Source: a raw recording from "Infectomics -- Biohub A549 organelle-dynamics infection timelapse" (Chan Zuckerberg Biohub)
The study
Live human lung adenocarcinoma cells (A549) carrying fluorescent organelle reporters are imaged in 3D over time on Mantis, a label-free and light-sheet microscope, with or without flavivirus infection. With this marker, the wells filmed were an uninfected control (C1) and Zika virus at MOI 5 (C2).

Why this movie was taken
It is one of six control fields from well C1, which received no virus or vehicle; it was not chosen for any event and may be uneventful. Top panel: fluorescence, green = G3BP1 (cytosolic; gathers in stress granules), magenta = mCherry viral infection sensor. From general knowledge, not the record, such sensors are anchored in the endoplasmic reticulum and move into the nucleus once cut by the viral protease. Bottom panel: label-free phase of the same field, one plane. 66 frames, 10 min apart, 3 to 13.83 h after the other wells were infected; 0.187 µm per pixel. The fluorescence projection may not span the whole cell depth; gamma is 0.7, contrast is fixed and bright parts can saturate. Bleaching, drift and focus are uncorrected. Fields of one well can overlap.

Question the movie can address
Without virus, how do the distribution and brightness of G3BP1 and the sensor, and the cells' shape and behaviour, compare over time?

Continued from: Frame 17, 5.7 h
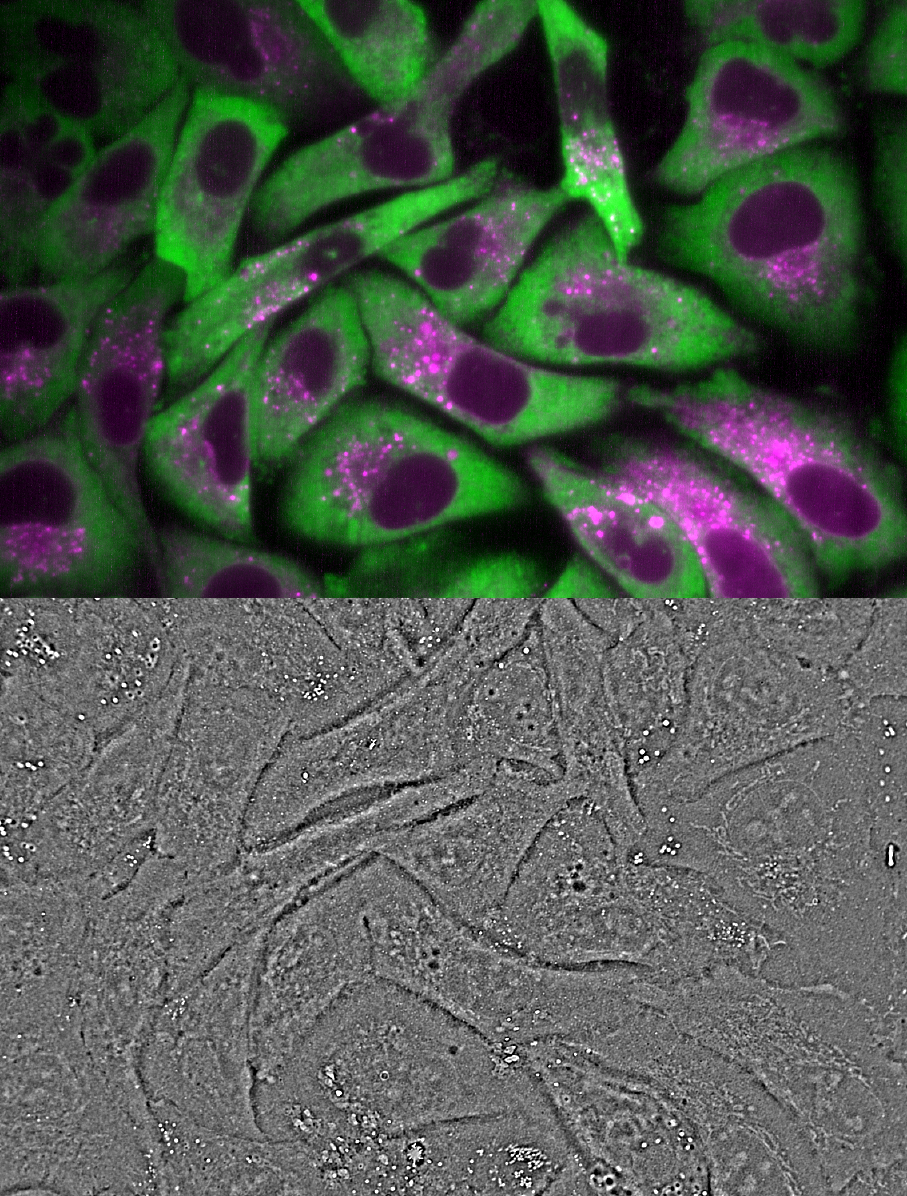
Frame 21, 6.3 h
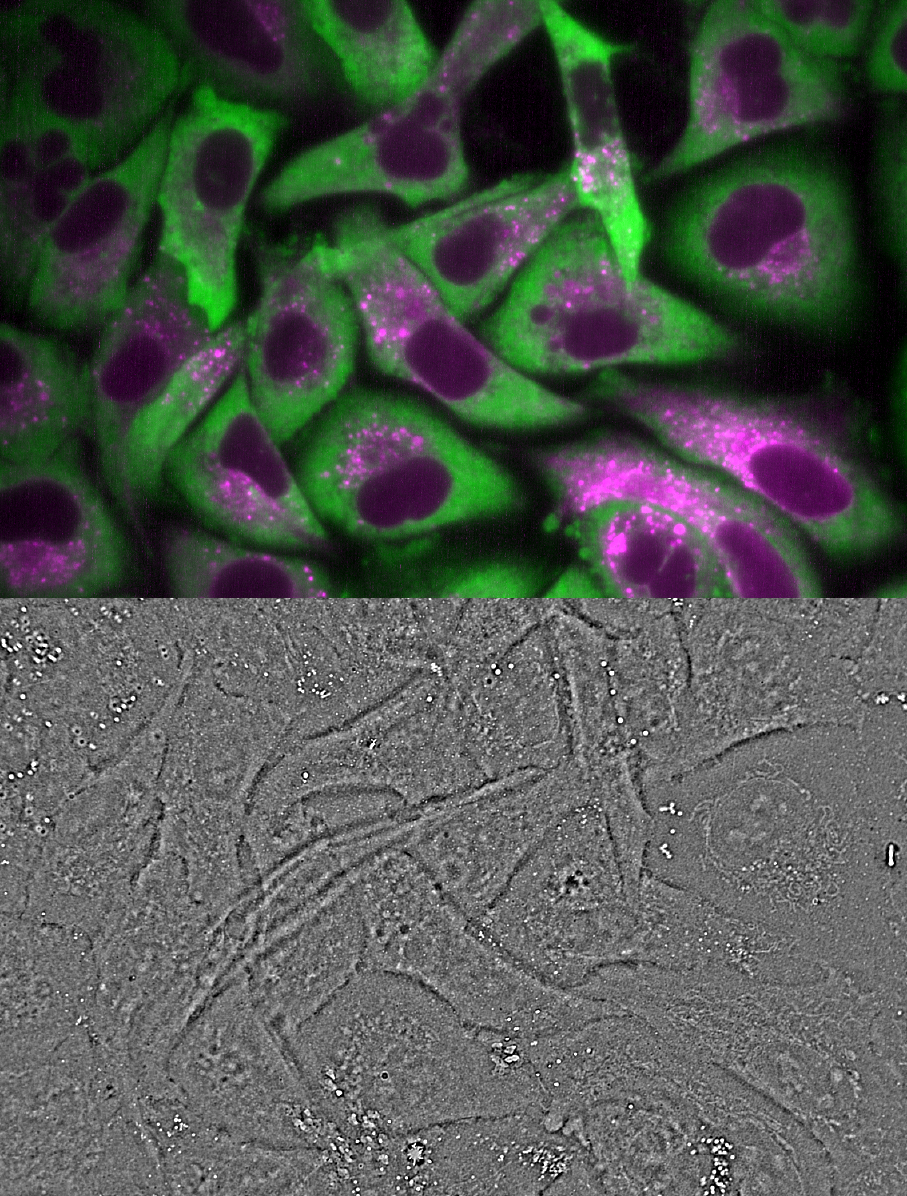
The long spindle appears to be climbing over its neighbours rather than simply sliding between them, as I wrote at 5.7 h. Its nucleus stalls, and by 6.3 h its middle disappears from fluorescence, leaving a ragged G3BP1 patch on one side and a puncta-bearing end on the other. Phase still shows a continuous ridged body, so it has probably risen out of the imaged depth rather than divided or fragmented. Crowding by the spreading daughters may push it up. The peripheral G3BP1 blobs, visible from 6.2 h, are probably ruffles or blebs, not stress granules.

The cell with large sensor puncta pulls in its long process and rounds, mostly after 6.0 h, leaving G3BP1-filled blobs at its margin, while its sensor-rich neighbour spreads into the vacated space. Its nucleus remains distinct, so mitosis is not established. Elsewhere, an angular cell extends a toothed front about 6 µm. Nuclei show no clear sensor gain.

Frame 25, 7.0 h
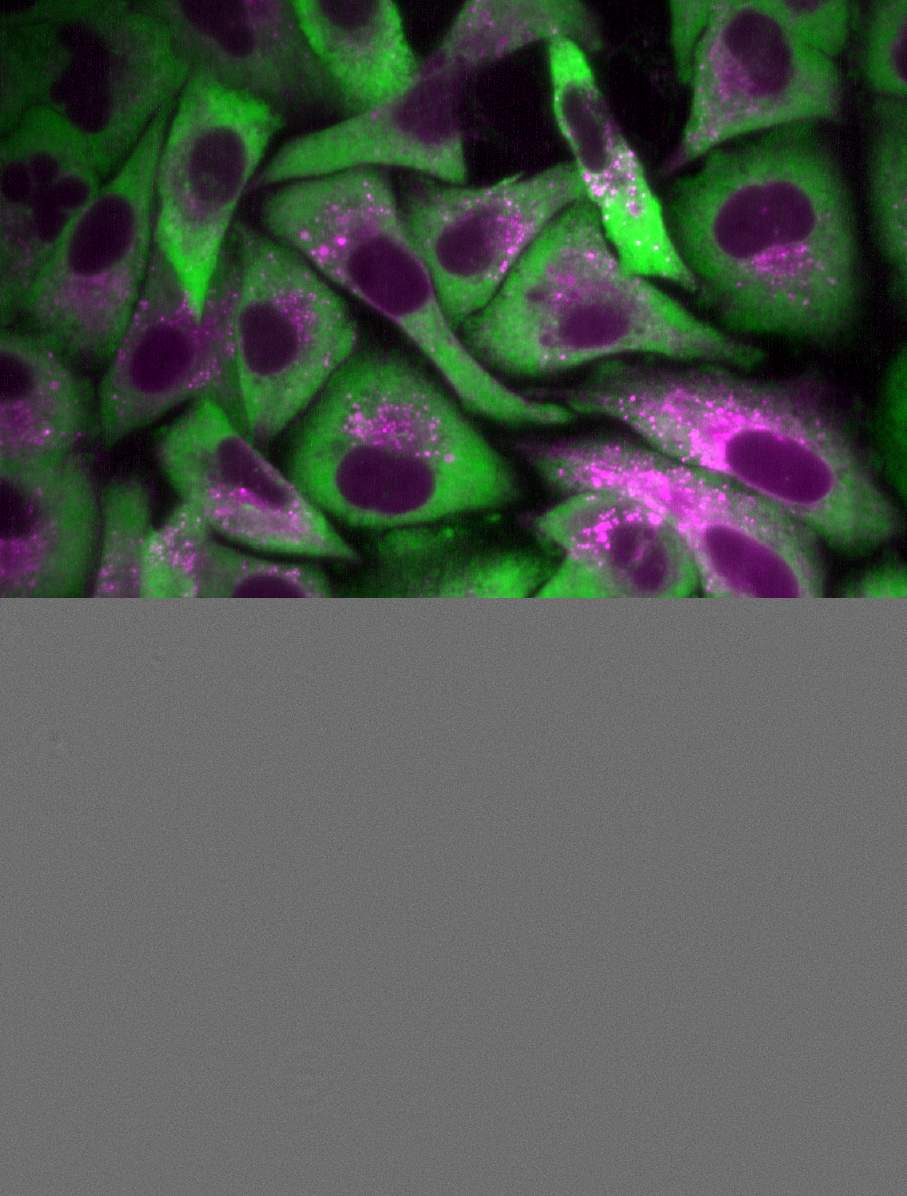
The climbing spindle is probably coming down on the far side of its neighbours. Its puncta-bearing end broadens against the substrate by 6.5 h, then the puncta travel roughly 29 µm onward by 7.0 h. Through 6.8 h phase still shows a thin ridge crossing the other cells, so a long trailing part remained above them; at 7.0 h phase is uninformative. The spindle's nucleus is still not identifiable in fluorescence.

The cell with large sensor puncta beneath its former path polarises and advances. From 6.5 h its front fans into the space where the ragged G3BP1 patch lay, its nucleus follows by about 16 µm, and its opposite end narrows into a tail. Relief from crowding may have allowed this.

The cell that rounded at 6.3 h keeps its nucleus, loses its marginal blobs and respreads, arguing against mitosis and for a transient contraction. No clear stress granules or sensor import appear; hazy nuclei probably reflect overlying cytoplasm or focus.

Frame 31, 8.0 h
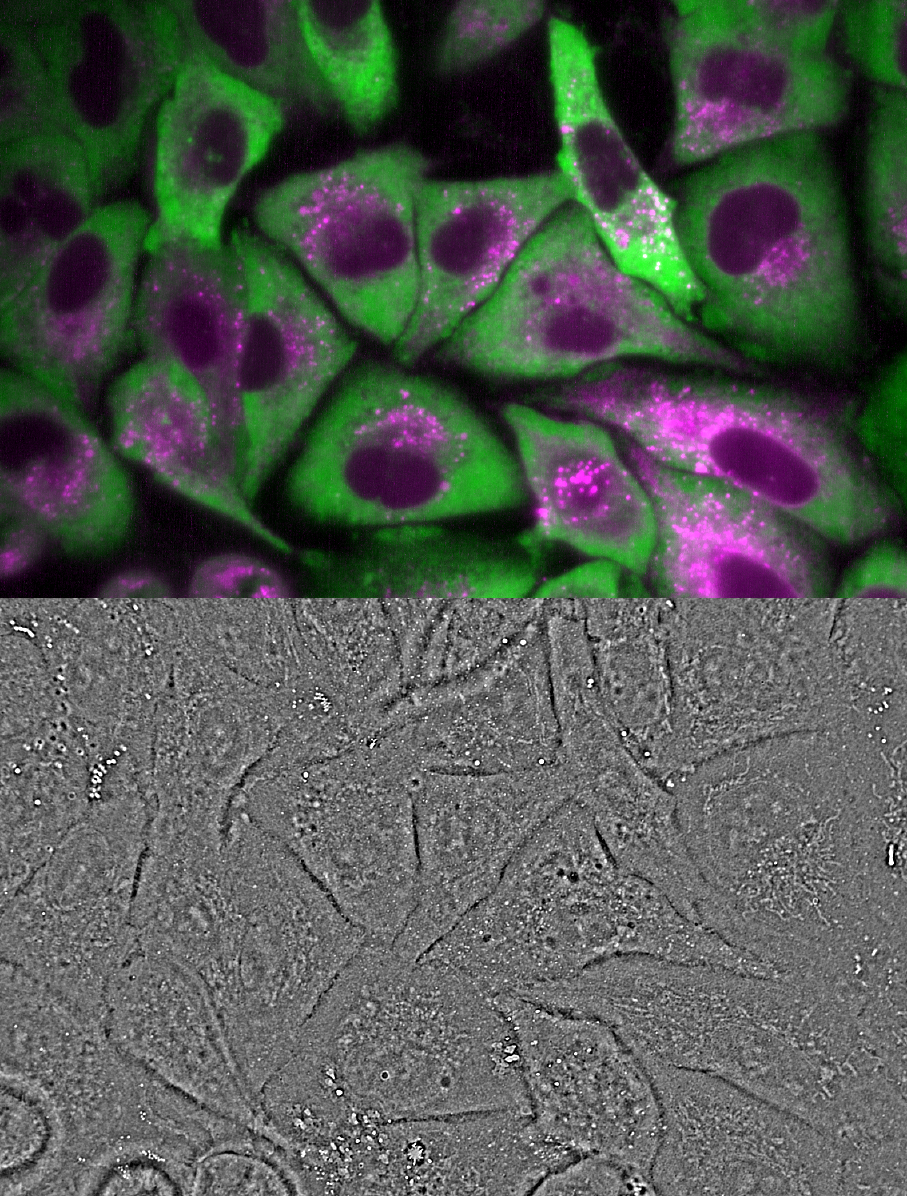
The central cell with large sensor puncta completes a cycle of tail release. Its tail thins steadily until 7.8 h, when an 18 µm strand still reaches its neighbours, and within ten minutes that strand is gone. Slow draining of cytoplasm and then sudden recoil suggest that myosin tension was held until the last adhesions failed. The cell becomes polygonal against its neighbours while its nucleus turns from diagonal to nearly horizontal, probably as cytoskeletal forces rebalance.

The dim cell beside the reporter-poor ones also withdraws abruptly after 7.8 h. Phase retains a thick ridge there, so some of it may have lifted out of the imaged depth. A cell near the lower edge instead advances about 17 µm, stretching a long new tail behind it.

Several cells at that edge round up by 8.0 h, with thick phase rims. In one, the G3BP1-poor nucleus seen at 7.8 h is gone and G3BP1 fills its place among sensor puncta, which favours mitosis; for the others contraction or detachment remain possible. Elsewhere G3BP1 stays without clear stress granules, and sensor haze over crowded nuclei does not establish import.

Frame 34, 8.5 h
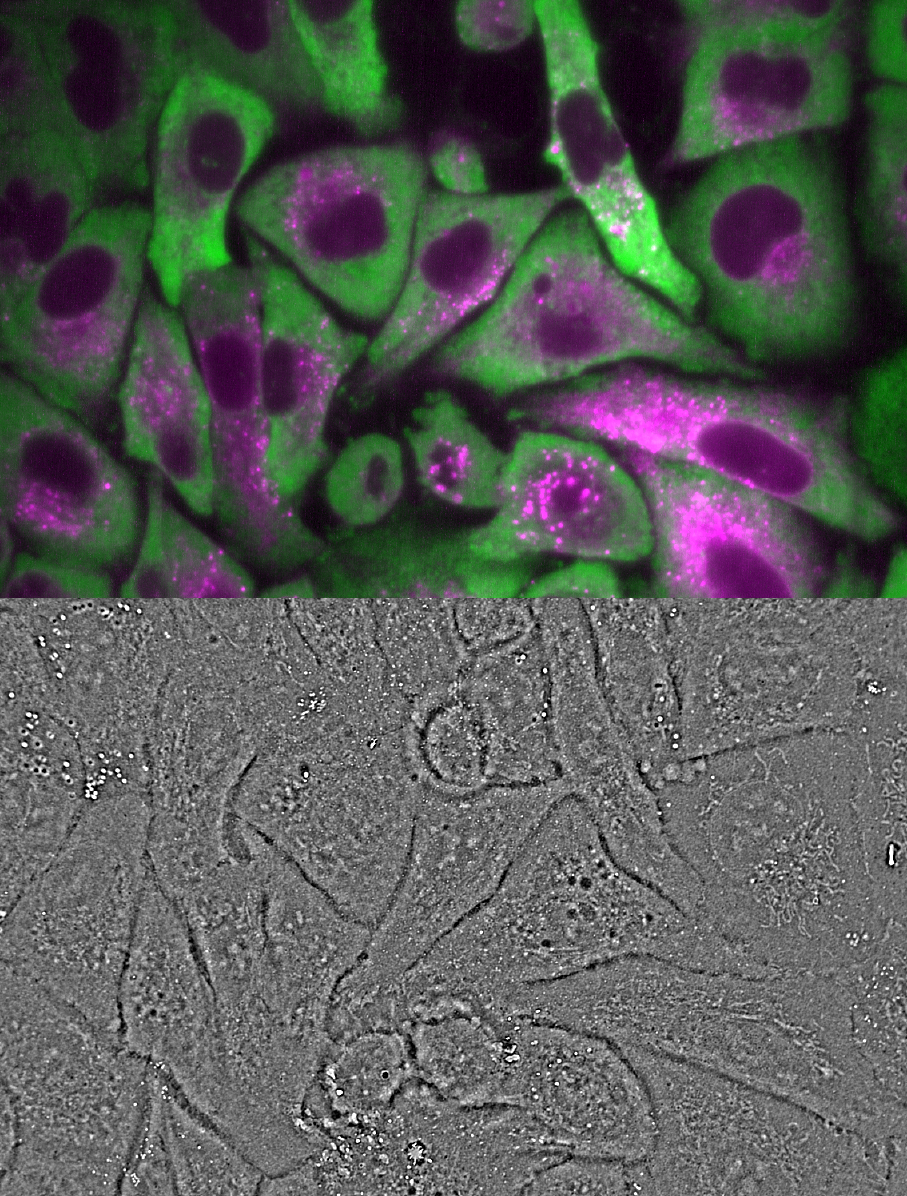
The central triangular cell with the lobed nucleus divides within about 20 minutes. Its nucleus is intact at 8.2 h. By 8.3 h it has rounded to about 19 by 24 µm, its nuclear boundary is gone and G3BP1 fills the interior. By 8.5 h there are two daughters. One has an oval G3BP1-poor nucleus; the other has a scalloped margin, probably blebs or early ruffles, and inherits most visible sensor puncta. The puncta already lay in a band on one side of the mitotic cell, so this uneven inheritance probably reflects their position before cytokinesis.

The dim cell beside the reporter-poor ones probably divided too: phase shows a rounded, lobed body at 8.2 h, then two separated round cells. Its withdrawal at 8.0 h was therefore more likely mitotic rounding than simple lifting.

Spread cells replace the rounded cells near the lower edge, so division or recovery is likelier than detachment. No clear stress granules accompany any of this.

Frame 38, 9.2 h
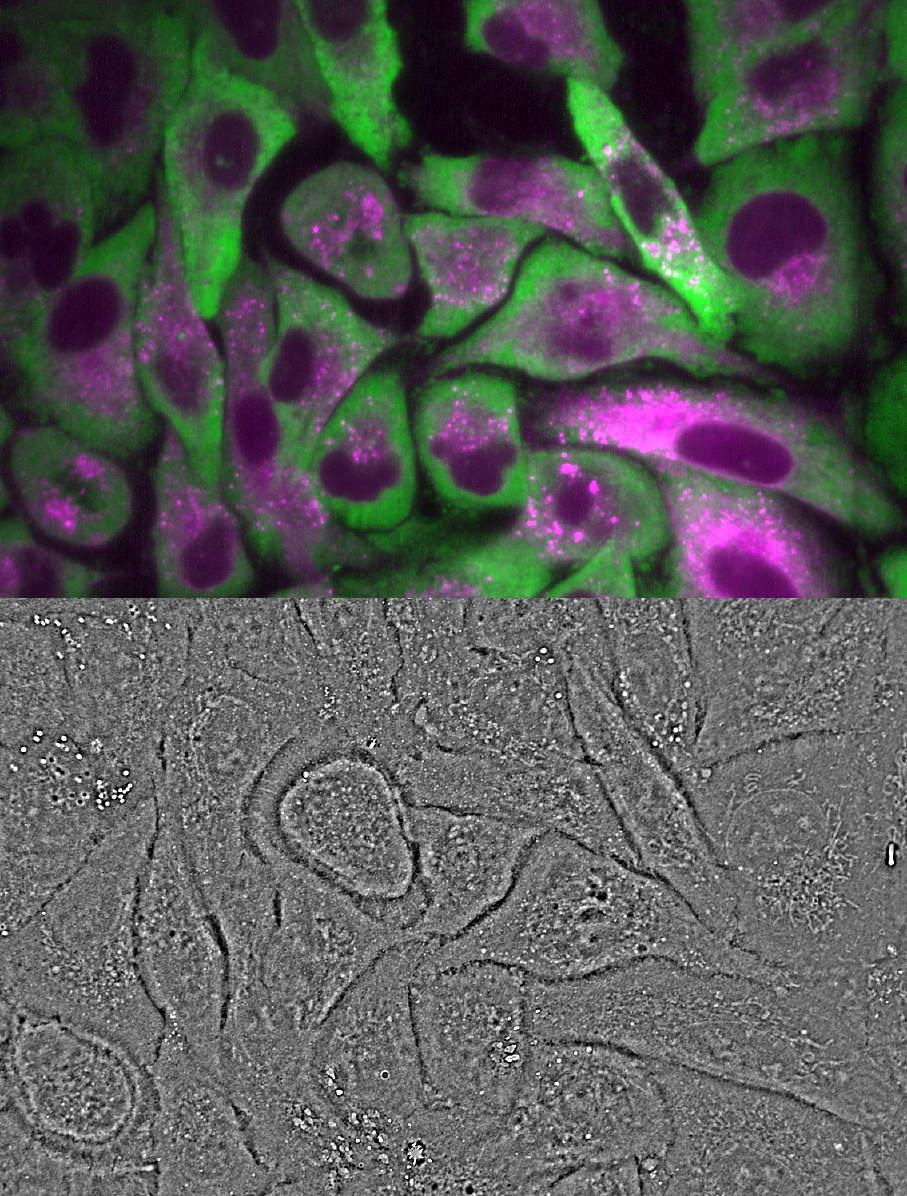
Two more cells have entered mitosis, both within the last ten minutes. The broad cell left of centre and one near the lower edge still have intact nuclei at 9.0 h. By 9.2 h each has rounded to about 21-25 µm with a thick phase rim, and G3BP1 has mixed into the nuclear space. Sensor puncta form two main groups across each cell, perhaps gathered near the spindle poles, though no spindle is labelled.

The daughters of the triangular cell regrow large nuclei and flatten. Their nuclei become lobed and curve around puncta, probably at the centrosome. Puncta are clear in both from 8.7 h, so the uneven inheritance I described was at least partly an effect of imaging depth.

The dim cell's two bodies respread with nuclei, confirming division. The bright spindle draws in its rear and its nucleus advances about 13 µm. The narrow cell between loses its tail and its visible nucleus, but phase shows no rounding. No clear stress granules form.

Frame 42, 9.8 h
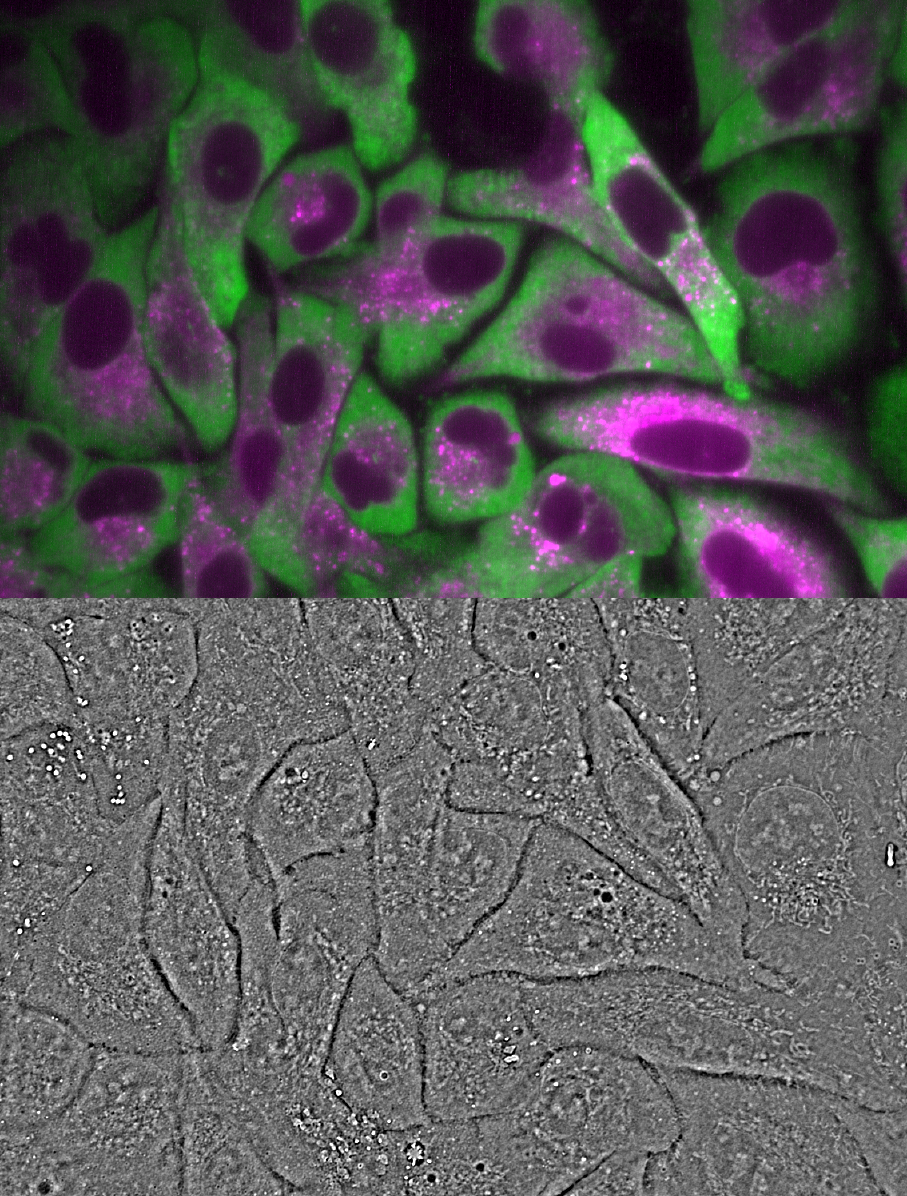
Both mitotic cells have divided on nearly the same schedule. By 9.3 h each is two constricted bodies, so anaphase and most of furrowing fell within one ten-minute gap. By 9.5 h G3BP1-poor nuclei have reformed, and the daughters are flat in phase by 9.8 h. In the upper pair, one daughter stays round longer, while its sister presses so closely against the narrow neighbour that together they look binucleate. Overlap is likelier than fusion, as the neighbour's own nucleus re-emerges from 9.3 h; its disappearance at 9.2 h was therefore probably due to overlying cytoplasm or focus.

In one daughter of the triangular cell, the lobed nucleus swings from below its sensor puncta, round one side, to above them by 9.7 h. Dynein pulling on microtubules may drive this, and the nucleus still curves around the puncta, consistent with a centrosomal hub. Its sister's nucleus turns much less.

Division again leaves G3BP1 smooth, without clear stress granules, and the new nuclei exclude most of the sensor.

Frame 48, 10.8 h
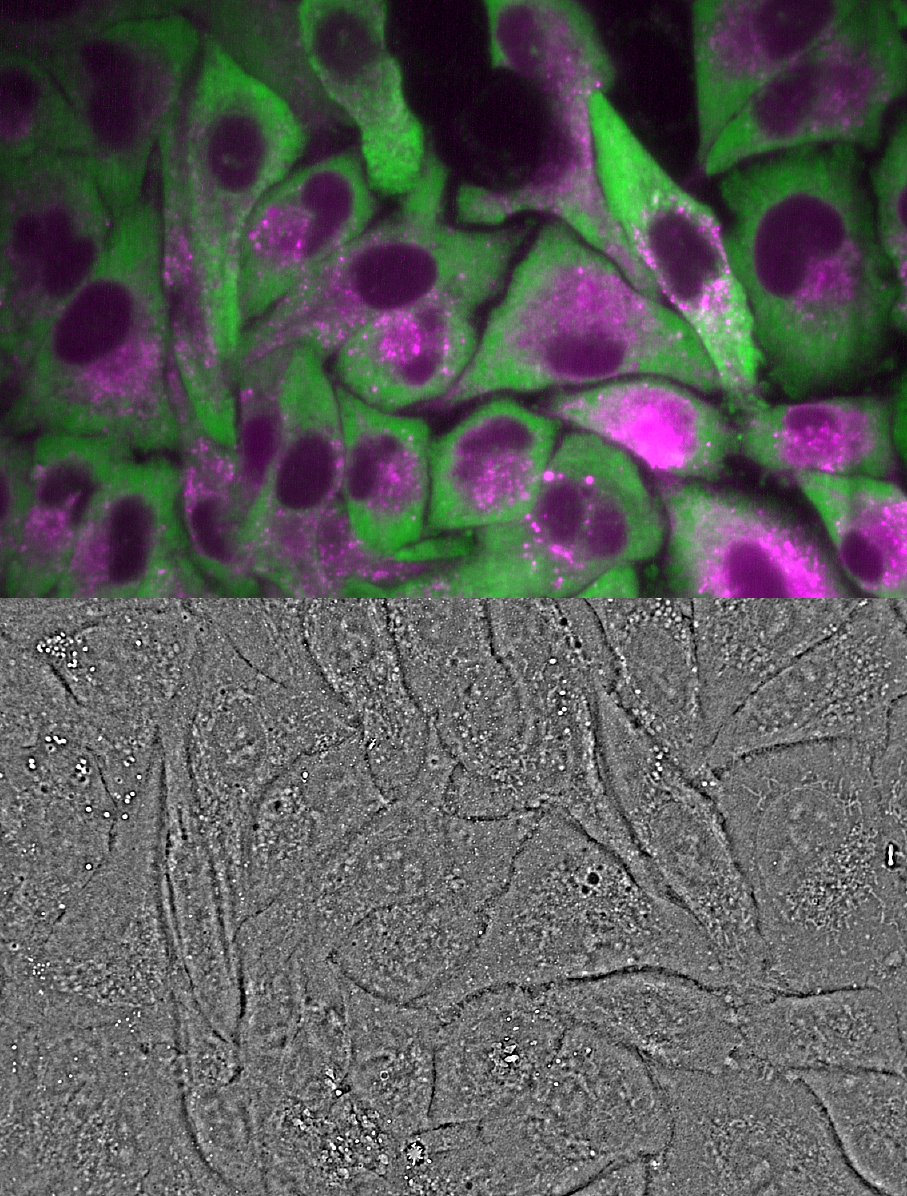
The sensor-rich elongated cell enters mitosis and divides, showing nuclear boundary loss before rounding. Its nucleus is still a smooth oval at 10.2 h. By 10.3 h the boundary is ragged and sensor has spread into that space, yet the cell remains spread, probably because envelope breakdown outpaced adhesion disassembly. By 10.5 h it has contracted into a two-lobed body with a furrow, and by 10.7 h two daughters respread end to end. Condensation and segregation therefore fell within roughly 20 min.

One daughter carries much brighter sensor, and its small G3BP1-poor nucleus, visible at 10.7 h, is masked by glare at 10.8 h. Overlying, saturated cytoplasm is likelier than import; without virus, this would be an easy false positive.

The apparently binucleate pair now shows a separate outlined body with its own nucleus and puncta below the large nucleus, further supporting overlap over fusion. On the left, two neighbours narrow side by side into ridged spindles. No clear stress granules appear.

